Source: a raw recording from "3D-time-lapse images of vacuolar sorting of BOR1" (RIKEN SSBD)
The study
BOR1 is a plasma-membrane borate exporter of Arabidopsis roots, already known to be ubiquitinated, endocytosed and sent to the vacuole when boron is plentiful. The authors ask whether adaptor complexes AP-3 and AP-4 take part, mostly by confocal imaging of BOR1-GFP in controls and ap3 and ap4 subunit mutants at seven times, 3 to 120 min, after a shift from 0.5 to 100 uM boric acid.

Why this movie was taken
It is the collection's one short super-resolution (SCLIM) 3D time-lapse of both proteins. It shows a root epidermal cell of a living 4- to 5-day-old seedling about 10 min after the shift; no stimulus is recorded during filming. Green: BOR1-GFP. Magenta: AP4M-TagRFP, AP-4 mu subunit, marking the vacuolar-trafficking zone of the trans-Golgi network. Left: before deconvolution; right: same recording deconvolved, which adds grain and may alter brightness over time. Each panel is 9.6 x 11.4 um, a maximum projection of 9 planes 0.3 um apart, so white overlap may come from different depths. Ten of 20 original frames, 4 s apart (archive's interval, unchecked), 0 to 36 s; lightly smoothed, fixed contrast, no bleach correction added. A tiny motionless magenta dot at bottom centre is probably an artefact.
Question the movie was meant to answer (inferred): where are BOR1-GFP and AP4M-TagRFP relative to each other after the shift, and does this change over seconds?

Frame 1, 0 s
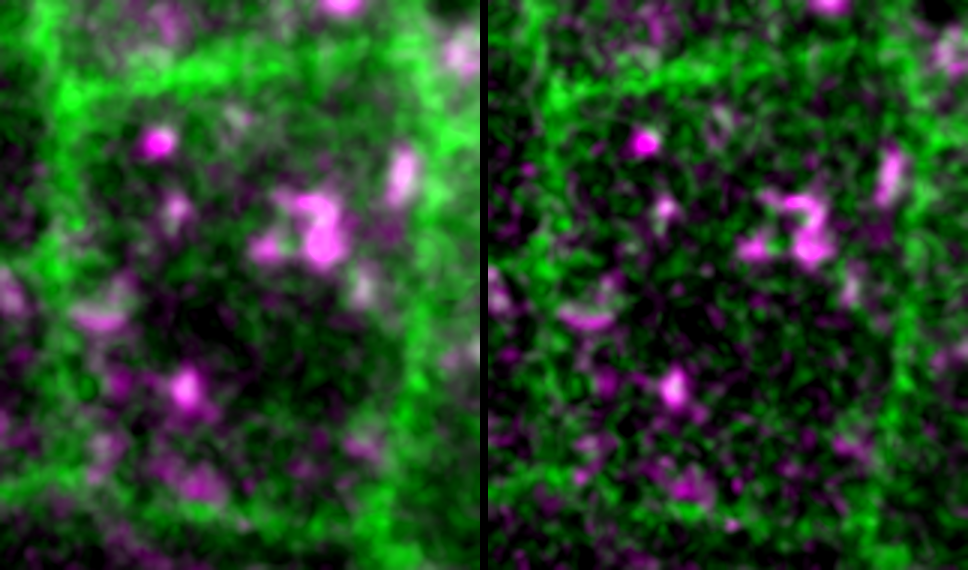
This root epidermal cell is about ten minutes into disposing of a transporter it no longer needs. BOR1 exports borate across the plasma membrane, which helps move boron toward the xylem when it is scarce. When boron is plentiful, BOR1 is known to be ubiquitinated, endocytosed and carried through the trans-Golgi network (TGN), which also serves as the plant early endosome, and multivesicular bodies to the vacuole. AP-4 is an adaptor complex that gathers cargo at the TGN; whether it handles BOR1 is the question here.

Much BOR1-GFP is still at the cell surface, outlining the side and end walls, so removal is far from complete. Neighbouring cells' membranes contribute to these lines. AP4M sits inside on a handful of separate bodies, mostly around half a micrometre across, plus a hooked cluster nearly 2 µm wide, as expected of dispersed plant TGN. BOR1 overlaps several of them, but unevenly: one compact body is almost purely AP4M, a crescent near the side wall carries AP4M along one edge with BOR1 beside it, and BOR1 occupies a pocket between the cluster's arms. This suggests cargo and adaptor occupy adjoining zones, though projection could superimpose separate organelles. The dim cell centre is probably vacuole or nucleus.

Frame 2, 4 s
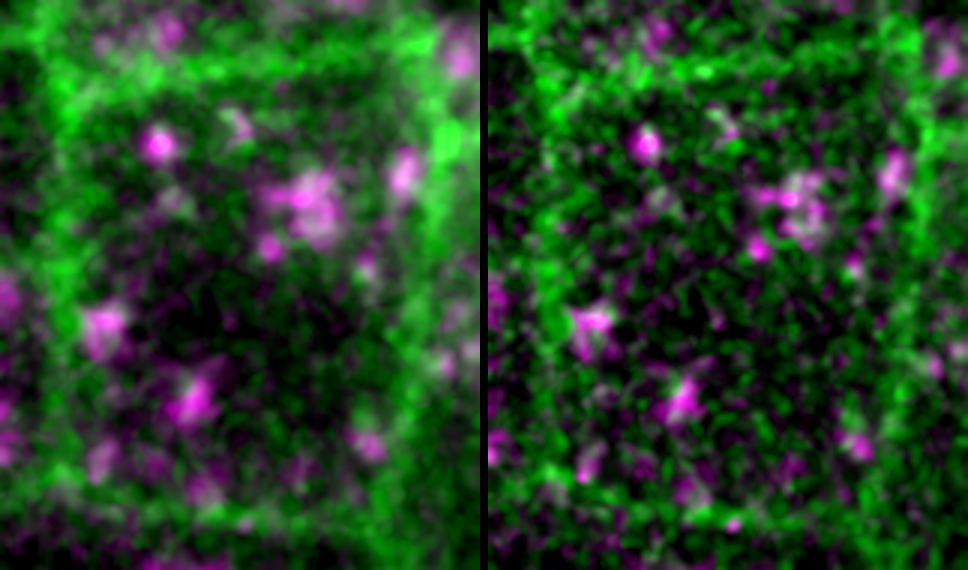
The TGN bodies keep their addresses but are reshaped within four seconds, so the AP-4 zone is a mobile structure on an organelle that is itself turning or deforming. In the hooked cluster, AP4M's bright lower lobe gives way to a paler, loosely ring-like area mixed with BOR1, and its strongest signal now lies near the upper arm. The small AP4M body beside it stays put, suggesting a separate organelle. The crescent by the side wall becomes a thicker, notched body about 1.2 µm long, with AP4M concentrated at its upper end, a weaker arm below, and BOR1 along the edges.

Tumbling or movement in depth, probably driven by actin and myosin as in other plant cells, could explain this. So could AP-4 exchanging on the membrane, since adaptors can turn over in seconds; one interval cannot separate them. The compact body I called almost purely AP4M now has BOR1 along its upper edge, so it is not cargo-free. Surface BOR1 shows no clear loss, as expected if clearance takes many minutes.

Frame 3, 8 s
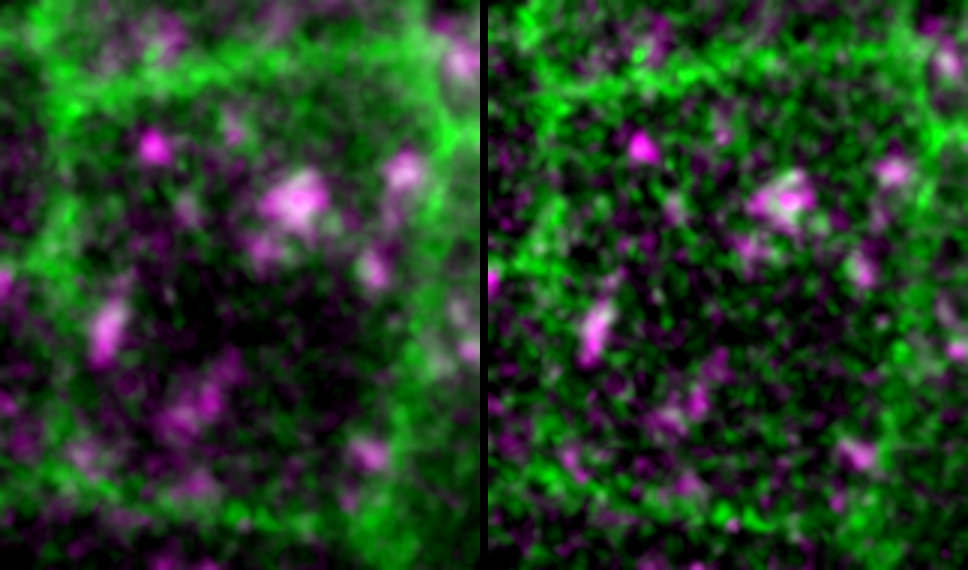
The AP-4 zones keep changing shape while mostly holding their places, and AP4M and BOR1 stay paired but not blended. The hooked cluster draws into a compact body about 1.3 µm across, its AP4M-rich core bordered by mixed and BOR1-richer signal, and BOR1 over it is about half again as strong above its surroundings as at 4 s. That suggests cargo-bearing membrane drawing together with the AP-4 zone, or two TGN bodies now overlapping in depth. The small AP4M body beside it fades into a looser mixed patch. By the side wall, the former crescent becomes a rod about 1.5 µm long, lying nearly parallel to the wall, with AP4M dominating its lower end and BOR1 stronger towards the upper end; a flattened cisterna turning edge-on would look like this, as would real stretching.

Lower in the cell, a bright body breaks into dim patches, through AP-4 release or movement out of the imaged depth. The compact AP4M body has lost its BOR1 edge, so that contact may have been only a brief overlap. Surface BOR1 persists without clear net loss.

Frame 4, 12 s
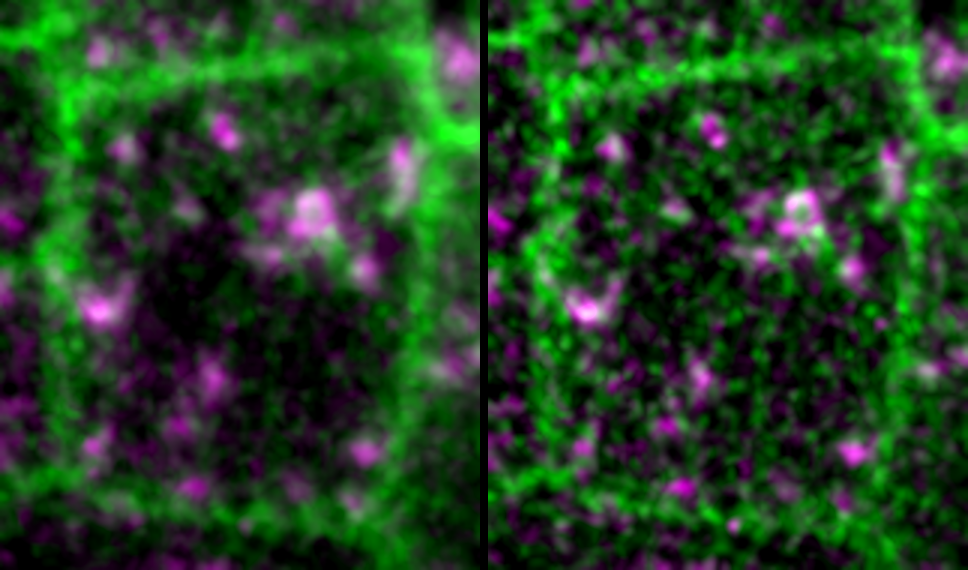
The AP-4 zones continue to remodel, and the two best-resolved ones open into curved shapes that fit tilting or bending membrane sheets. The central cluster becomes a ring about 0.9 µm across, with AP4M and BOR1 mixed around a dimmer, BOR1-tinged middle and a BOR1-rich spot on its outer edge. The ring probably shows AP-4 along the rim of a TGN cisterna seen face-on, though several small bodies side by side could look alike. The rod by the side wall becomes a cup with AP4M brightest at its base. Going from notched to rod to open again favours a turning or flexing organelle over lasting stretching.

The compact AP4M body is gone from its place. A paler body with AP4M and BOR1 together now lies about 0.6 µm away and is its likeliest successor. A two-lobed AP4M body lies about 1.5 µm away on the other side, but a faint mixed body was already there while the compact one was still in place, so it is probably a separate organelle whose AP4M has strengthened. A 4 s gap leaves some doubt. Surface BOR1 shows no clear loss.

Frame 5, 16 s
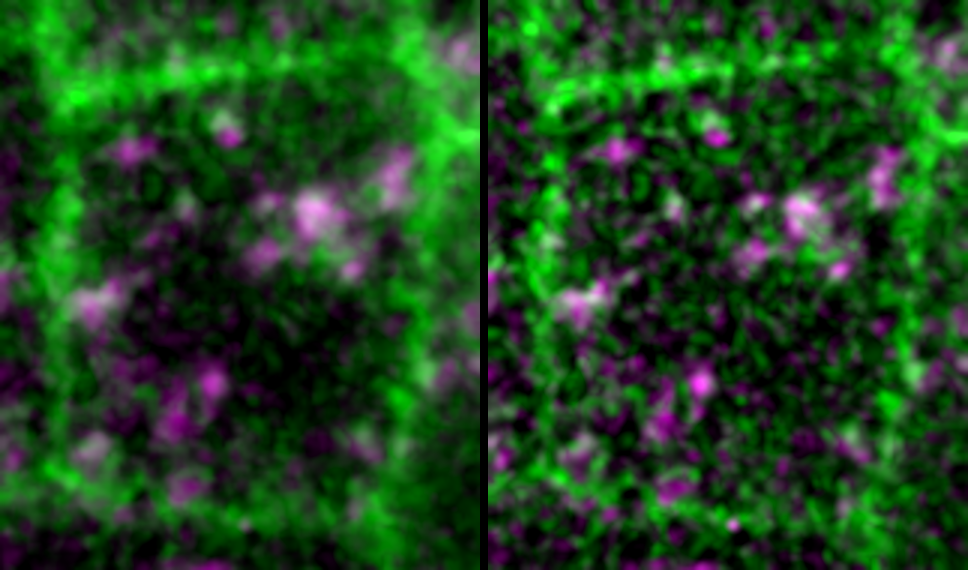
The balance of AP4M and BOR1 now shifts in opposite directions on different bodies, which suggests local movement and remodelling rather than one wave of cargo leaving the TGN. Near the upper end wall, the two-lobed AP4M body now has a BOR1-rich upper lobe beside an AP4M-rich lower one, while the paler mixed body nearby becomes mostly AP4M. BOR1 arriving next to an AP-4 zone could look like the first, but so could an organelle turning or two structures passing at different depths.

The central ring has filled into a compact mixed body about 1 µm across, so my face-on cisterna reading rests on a single frame and is weaker. The cup by the side wall becomes a branched body with mixed arms, again consistent with flexing or tilting. Lower in the cell, one AP4M body fades while another sharpens, which uniform bleaching alone would not produce. Surface BOR1 remains, without clear net loss.

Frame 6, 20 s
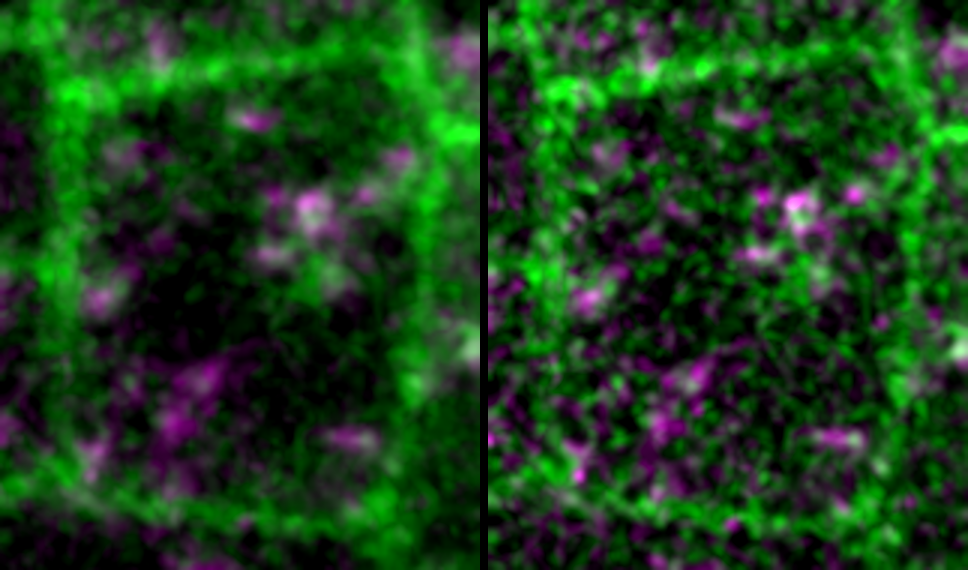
The TGN bodies keep cargo and adaptor side by side while the bodies themselves turn. The two-lobed body near the upper end wall had its BOR1-rich lobe above its AP4M lobe; now it lies flat, about 1 µm long, with mixed BOR1/AP4M signal at one end and AP4M at the other. If it is the same body, about half a micrometre away, rotation explains this better than the BOR1 arrival I considered at 16 s, and supports two zones on one organelle or two attached ones.

In the central cluster, AP4M now caps a BOR1-richer pocket, an arrangement like the ring at 12 s. Below it, the BOR1-rich patch already visible at 16 s spreads, while the small AP4M spot beside it disappears, through movement in depth or AP-4 release. The body that had become mostly AP4M turns pale and mixed again, so that shift was not lasting. By the side wall opposite the cup-shaped body, an elongated AP4M body gives way to two spots about 0.9 µm apart, perhaps fragmentation or one new arrival. BOR1 is now somewhat dimmer along three of the cell's four walls than at the start, but AP4M has dimmed far more, so bleaching is likelier than removal.

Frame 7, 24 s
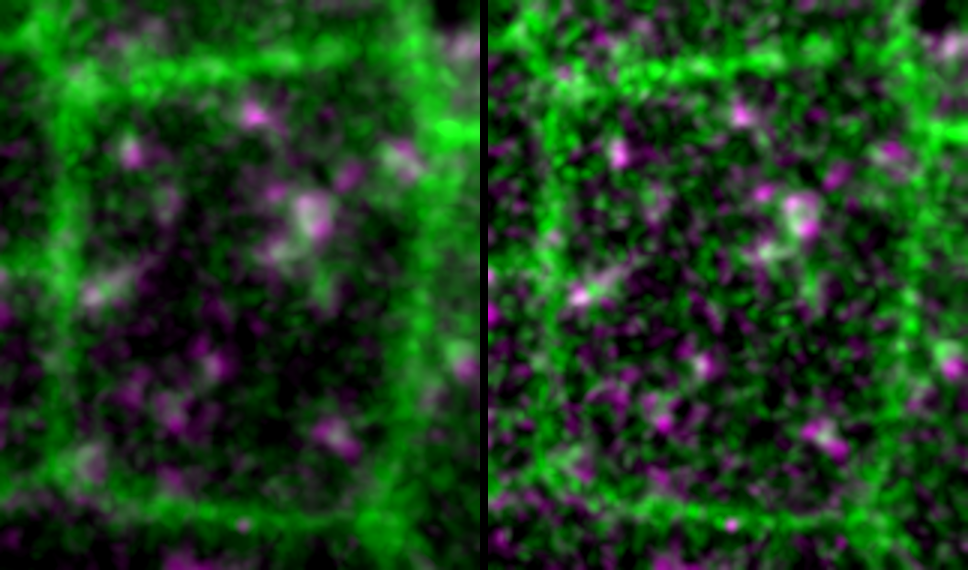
The TGN bodies keep AP-4 in small patches beside BOR1, and two now show such patches at opposite ends. In the central cluster, the AP4M cap gives way to a mixed body about 1 µm long, with AP4M spots at its upper and lower ends and BOR1 between. A body near the lower end wall looks similar; it has also moved about 0.6 µm from the side wall toward the cell interior since 16 s, slowly enough to suggest tethered or short-range transport, not streaming. One organelle could carry several AP-4 zones, but two bodies overlapping in depth could look the same. BOR1 below the cluster thins to a strand.

The body by the side wall is a rod again. At 8 s it lay nearly parallel to the wall; now it leans about 40° further toward the interior, with its AP4M-rich end still the one nearer the wall and BOR1 stronger behind it. A recurring polarity fits one organelle that tilts while its zones keep their order, though the shapes in between leave that uncertain. The two AP4M spots by the opposite wall are now about 1.2 µm apart, so they are probably separate bodies. The pale body near the upper end wall is AP4M-rich again, a fluctuation rather than a trend. Surface BOR1 shows no further clear loss.

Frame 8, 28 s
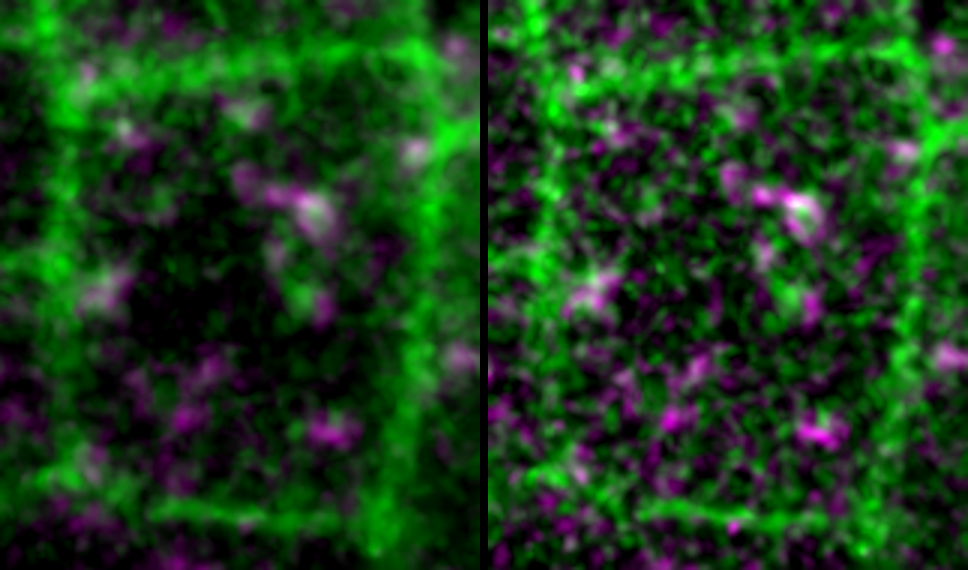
The central TGN cluster returns to an arrangement seen before: AP4M curves around a BOR1-richer middle in a body about 1 µm across, much like the ring at 12 s and the cap at 20 s. This recurrence strengthens the idea of AP-4 at the edge of a BOR1-containing membrane, perhaps a tilted cisterna, though overlap in depth remains possible. AP4M spots now form a nearly continuous row from this body toward the cell interior. The nearest spot has held almost the same place since 20 s, so the row is probably a resident neighbour touching or overlapping the main body, although a tubular link is possible.

Below, the BOR1 strand becomes a compact patch with AP4M about half a micrometre away. AP-4 recruitment could do this, but so could a passing TGN body. The rod by the side wall branches again, as at 16 s, which favours flexing or turning. Near the lower end wall, AP4M now runs along one side of its body, so the two-ended pattern I described was not stable. BOR1 still outlines the whole cell; its modest dimming since 0 s remains more consistent with bleaching than with clearance.

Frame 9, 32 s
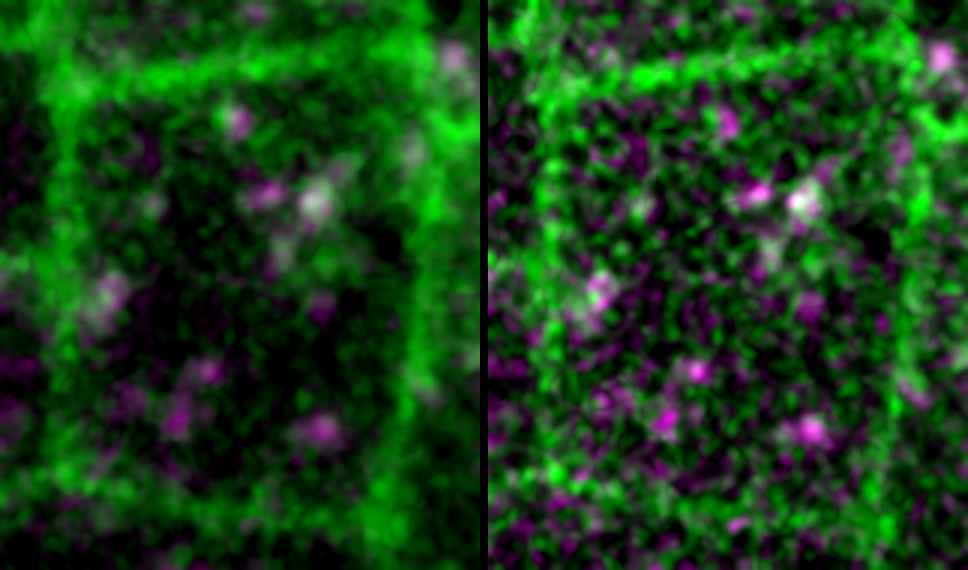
The row of AP4M spots beside the central TGN cluster has broken up, so it was probably neighbouring bodies in brief contact or overlap, although a severed tubular link remains possible. The inner spot holds its place, as it has since 20 s, with a gap now separating it from the main body about 1 µm away. That body loses its AP4M curve and becomes a compact patch of closely overlapping AP4M and BOR1, again consistent with tilting.

Below, the AP4M spot stays while BOR1 beside it thins out and a diffuse BOR1 patch appears nearly 1 µm away. The pairing lasted about one frame, so a passing membrane now fits better than the AP-4 recruitment I suggested at 28 s. Near the upper end wall, an AP4M crescent with BOR1 on one side appears where the two-lobed body had been, repeating the side-by-side arrangement, while the pale body nearby is barely detectable. BOR1 looks weaker along the lower end wall but stronger along the upper one, suggesting a focus change rather than clearance.

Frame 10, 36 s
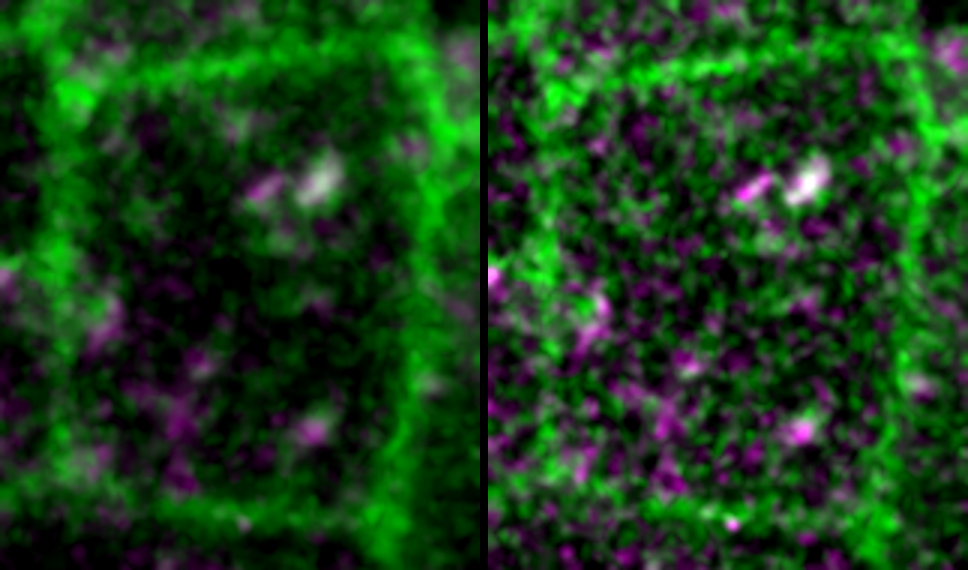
The two bodies at the centre stretch or turn edge-on together, while AP-4 and BOR1 stay close on both. The main body shifts about 0.4 µm and becomes a plate about 1.1 µm long in which the two overlap closely. BOR1 over it now stands more than twice as far above its surroundings as at 0 to 4 s, although both labels have dimmed across the cell. Cargo gathering there, membrane compacting, or a BOR1-rich membrane coming into the same line of sight would all do this. The inner AP4M spot, still about 1 µm away, becomes a parallel rod with BOR1 by one end. Parallel cisternae or shared pull along actin could explain the alignment, but so could movement during the z-stack.

By the side wall, AP4M curves along the inner side of a BOR1 patch. The crescent-bearing body near the upper end wall fades to a faint mixed patch, probably by leaving the imaged depth, although AP-4 release is possible. The body near the lower end wall has travelled about 1.1 µm inward since 16 s.

Over 36 s, BOR1 and AP-4 are repeatedly neighbours or partly overlap, in arrangements that change within seconds. Surface BOR1 has dimmed by roughly a fifth, probably through bleaching. All this fits BOR1 passing through AP-4-bearing TGN, but does not show that AP-4 sorts it.

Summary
About ten minutes after the boron rise, this root epidermal cell is probably sending BOR1 from its plasma membrane through the TGN toward the vacuole, a route known from other work [PMC8136889]. Much BOR1 still lines the surface. Its signal falls by roughly a fifth over 36 s before deconvolution, but stays nearly level after it. In other work about 19% of root-tip BOR1-GFP remained after 3 h [PMC8136889], so clearance should remove only about 1% in this time; bleaching, with some focus change, is the likelier cause.

AP4M marks scattered TGN bodies that mostly keep their neighbourhoods while their apparent shapes change within each 4 s. The central cluster goes from hooked (0 s) to compact (8 s), a ring (12 s), a compact body (16 s) and an AP4M cap or curve beside BOR1 (20 and 28 s), then a mixed plate beside a parallel AP4M rod (36 s). A body by the side wall changes from crescent (0 s) to rod (8, 24 s), cup (12 s) and branched (16, 28 s) forms; both times it is a rod, its AP4M-rich end is the one nearer the wall. Another, near the lower end wall, moves about 1.1 µm inward between 16 and 36 s. Turning, flexing and short-range movement, probably driven by actin and myosin, would explain much of this. AP4M dims strongly, so bleaching limits any claim that AP-4 leaves membranes.

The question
Partly. BOR1 and AP4M often occupy the same or touching bodies without matching completely: across the cell interior they coincide more than chance placement predicts at every time, with no trend. AP4M lies beside or around BOR1 at 12, 20 and 28 s, overlaps it closely at 36 s, and has little BOR1 in the compact body at 0 and 8 s. The arrangement does change over seconds. In most bodies it fluctuates, but in the central body BOR1 contrast more than doubles, mainly by 8 s and again at 32 to 36 s. There is no consistent transfer of BOR1 out of AP-4 zones.

The projection cannot separate shared membranes from organelles at different depths, and 4 s gaps leave some identities uncertain. BOR1 also cycles through endosomes when boron is low [PMC8136889], so its presence at TGN need not mean it is bound for the vacuole. Without an earlier time point or a mutant, the movie cannot show that boron caused these contacts or that AP-4 sorts BOR1.

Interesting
AP4M repeatedly borders a BOR1-richer middle in the central body (12, 20, 28 s; at both ends at 24 s). AP-4 may form on cisternal rims while cargo fills the interior. Earlier work places AP-4 and AP-1 in different zones of one TGN and saw AP-1, but not AP-4, bud away [PMC7997971]; AP4M turning with its organelle fits that better than AP-4 departing. Confidence is low to moderate; single-plane analysis of the full z-stacks, with a third TGN marker, would test it.

BOR1 builds up on the central body while AP4M there declines, which uniform bleaching cannot produce. It may be cargo collecting at an AP-4 zone, or compaction or overlap in depth. Confidence is low, with one body; summed 3D signal over many bodies would tell.

One compact body near the upper end wall is AP4M-rich and BOR1-poor at 0 and 8 s, with only a brief BOR1 edge at 4 s. Some TGN may carry AP-4 but little BOR1, serving other cargo. If the paler body that follows it at 12 s is the same one, the imbalance is not lasting. Comparing many bodies before and after the shift, with another AP-4 cargo, would help.

BOR1-rich patches beneath the central cluster have little AP4M or only brief AP4M neighbours (16 to 32 s). They could be another TGN zone, multivesicular bodies or endocytic carriers. Confidence is low, given the weak signal; faster imaging with clathrin, AP-1 and multivesicular-body markers could identify them.

